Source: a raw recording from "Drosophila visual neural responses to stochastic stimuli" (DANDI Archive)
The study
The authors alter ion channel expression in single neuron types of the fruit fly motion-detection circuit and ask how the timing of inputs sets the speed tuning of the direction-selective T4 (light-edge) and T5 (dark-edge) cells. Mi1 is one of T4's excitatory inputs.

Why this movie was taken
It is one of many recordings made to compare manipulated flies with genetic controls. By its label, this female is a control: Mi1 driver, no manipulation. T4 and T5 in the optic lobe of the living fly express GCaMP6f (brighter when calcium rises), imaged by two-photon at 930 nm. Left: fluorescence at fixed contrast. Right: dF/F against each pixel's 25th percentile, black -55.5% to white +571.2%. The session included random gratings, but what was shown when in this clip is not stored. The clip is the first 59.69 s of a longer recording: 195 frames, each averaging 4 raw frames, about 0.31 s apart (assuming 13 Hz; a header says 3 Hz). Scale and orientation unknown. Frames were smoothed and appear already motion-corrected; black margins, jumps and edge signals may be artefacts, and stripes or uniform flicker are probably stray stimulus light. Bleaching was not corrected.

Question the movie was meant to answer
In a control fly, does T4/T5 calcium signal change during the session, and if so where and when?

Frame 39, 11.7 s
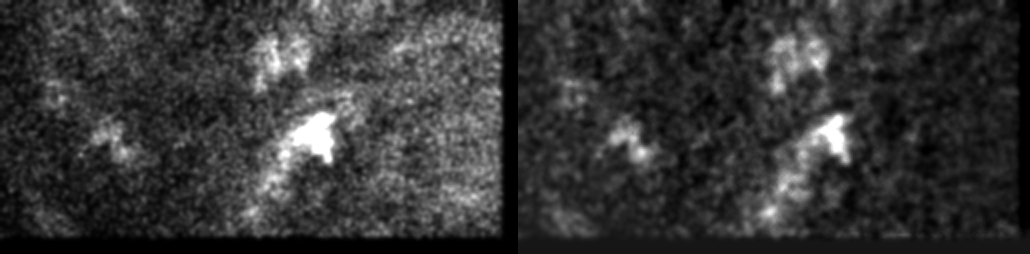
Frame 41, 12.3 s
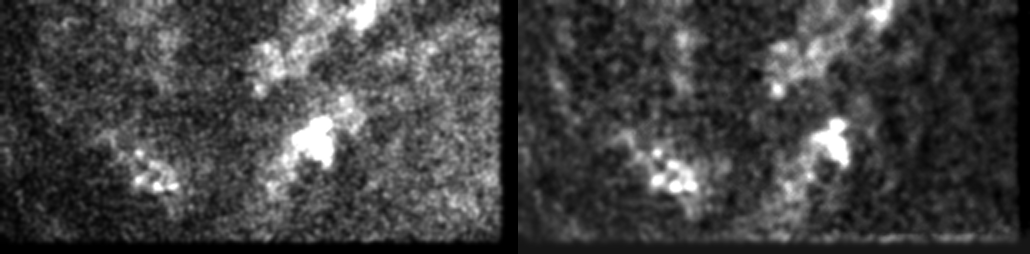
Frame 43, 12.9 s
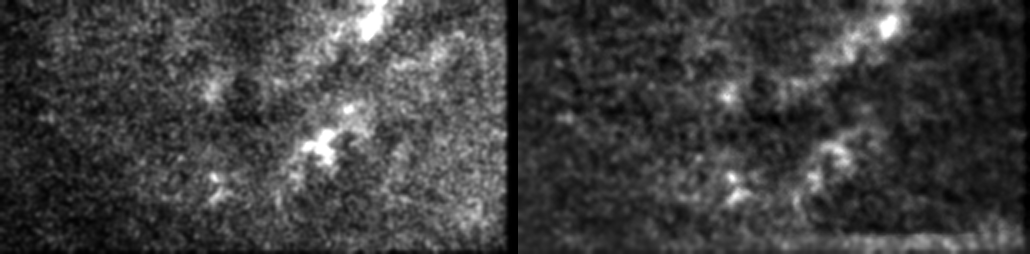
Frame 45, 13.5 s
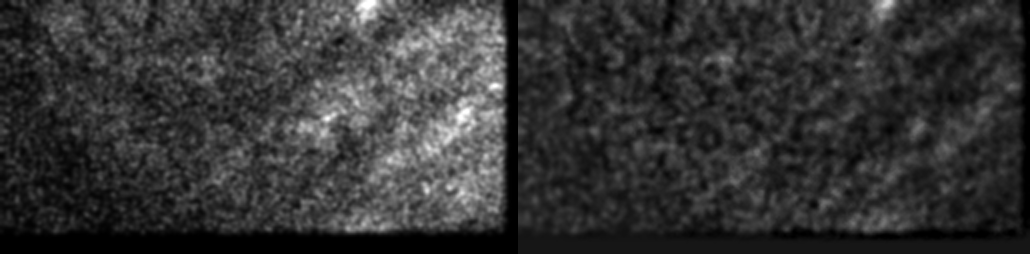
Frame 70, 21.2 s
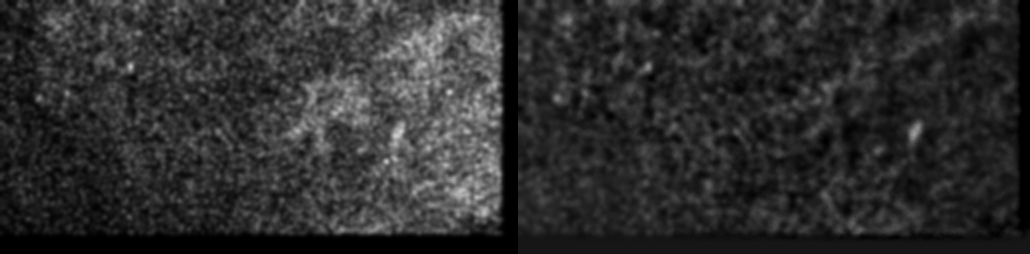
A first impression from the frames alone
Opposite-going flank sweeps appear to occupy two parallel, offset strips, whatever the light polarity. Seen: in the fixed close-up, the inward-running responses at 11.7-12.3 s (light rising) and 24.0 s (light falling) lie along nearly the same line on the outer side of the flank. The outward-running responses at 35.1 s (light high) and 47.4-47.7 s (light falling) lie further in, with little overlap. The offset goes with sweep direction, not with brightening or darkening. Established: T4 and T5 terminals with the same preferred direction share a lobula plate layer, and adjacent layers prefer opposite directions. Inference: the flank could contain two adjacent opponent layers, each holding T4 and T5 terminals. The notes treated it as one site whose sweep reverses. Caveat: the positions were read by eye, and the field is displaced differently in these frames (a margin on the opposite side at 23.7-24.0 s), which could create part of the offset.

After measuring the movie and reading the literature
Opposite motion lights neighbouring lobula plate layers
On one flank of a living fly's motion-detection centre, activity sweeping one way runs along an outer strip and activity sweeping back runs along a parallel inner strip, whether the screen brightens or darkens, as expected from known layers tuned to opposite directions.

Flies see motion with T4 cells, which respond to light edges, and T5 cells, which respond to dark edges. Both send terminals to the lobula plate, stacked in four layers with different preferred directions; neighbouring opponent layers prefer opposite ones. The first reader suspected that two such layers could be seen side by side in one control fly.

First, what could not be tested. The stimulus is not stored, there is no layer or subtype marker, and each condition occurs once in the clip. The cause is therefore inferred. And the rule holds on the left flank only: on the right limb of the same movie, responses group by brightening or darkening instead, and whole-field correlations are mixed.

The stored frames wander by up to about 8 half-size pixels, so I re-registered them on resting tissue with active pixels masked; two independent regions agreed to a median of 0.3 pixels. Four sweeps stand out on the flank. One pair, during rising and then falling light, runs down it. The other pair, again rising and then falling, runs back. In 6 of 7 bins along the flank, both outward responses peak further in than both inward ones; in one of those bins a response is weak, and the seventh breaks the order. The outer strip gave 101 and 135 units for inward sweeps and 13 and 19 for outward ones, against 15 in quiet frames. The inner strip gave 46 and 13 against 134 and 119, so the inward light sweep spills into it. Unregistered frames give the same grouping, and the tissue matches its resting pattern equally well in all episodes, so neither displacement nor focus made it. Averaging four raw frames could blur the strips but not sort them by direction.

Five other flies show bursts at similar times. Four show the outer-then-inner order, in 20 of 26 columns that could be scored, weakest in the slowpoke fly (3 of 6); in them the sweep also reverses. The fifth was too unstable to test.

The simplest explanation is that the flank crosses two opponent lobula plate layers, each with T4 and T5 terminals. A polarity split does not fit the flank, because each strip answers both brightening and darkening. A difference in retinal position is unlikely, because strips differ at the same position.

Nothing here is new. The direction map of the layers, shared by T4 and T5, is established, and ON and OFF edges have been imaged in these terminals in far more detail. The source paper could not be opened. The reading is right for the flank, and ordinary.

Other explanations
1. Frame displacement, motion correction, averaging or excerpting. Averaging 4 raw frames blurs displaced ones and could widen strips by a few px; the clip is the first minute, so it fixes one trial per condition; neither sorts strips by direction. Stored and re-registered frames agree, inward-ON and outward-ON have the same sign of x displacement yet different strips, and other2, other3, other5 have residual shifts under 1 px sd. About 0.02.
2. Change of focal plane between episodes. Template match is the same in all episodes and in quiet frames (0.75-0.77 vs 0.75), and the order repeats in other flies. About 0.02.
3. Strips split by light polarity (T4 versus T5). On the left flank each strip answers both rise and fall. On the right limb of this movie, grouping does follow polarity. About 0.03 for the flank.
4. One strip seen at different retinal positions. Compared at the same position along the flank, strips still differ and the sweep order reverses. About 0.03.
5. Lobula plate on one side and dendrites of T4 or T5 on the other. Dendrite bands would split by polarity; could explain the innermost outward-OFF strip. About 0.03.
6. Noise: nulls of 15-19 against 101-135 in the preferred strip.

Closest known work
Nearest: PMC8769539 (opened, passages): GCaMP6f in T4/T5 terminals, ON and OFF edges in eight directions, tuning mapped back onto the lobula plate layers. Nearly the same preparation and far fuller; nothing is left as new here.
PMC7069908 (opened, passages), review: reports Maisak et al. 2013, in which T4/T5 activity encodes a different direction in each layer, the same for T4- and T5-specific lines with gratings; adjacent opponent layers. Same principle.
PMC5582866 (opened, passages): layer 1 front-to-back, 2 back-to-front, 3 up, 4 down for T4 and T5. Same map; no sweeps.
PMC5047565 (opened, passages): cardinal gratings light separate sublayers of T4/T5 terminals. Gratings, not edges.
Maisak et al. 2013 itself: not opened; known here only through these papers.

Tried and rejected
Displacement as the source of the offset: rejected. Best-translation test: moving outward-ON by 14-16 px raises its correlation with the inward strips to 0.62-0.71, but the search stopped at 20 px and outward-OFF gave no useful match, so I do not rely on it. Whole-field correlations in the main movie go against the reading: within direction r 0.10 and 0.20, but episode 1 vs 3 r 0.31 and 2 vs 4 r 0.18. The right limb groups by polarity. The claim is therefore narrowed to the left flank. other6 gave no usable test.

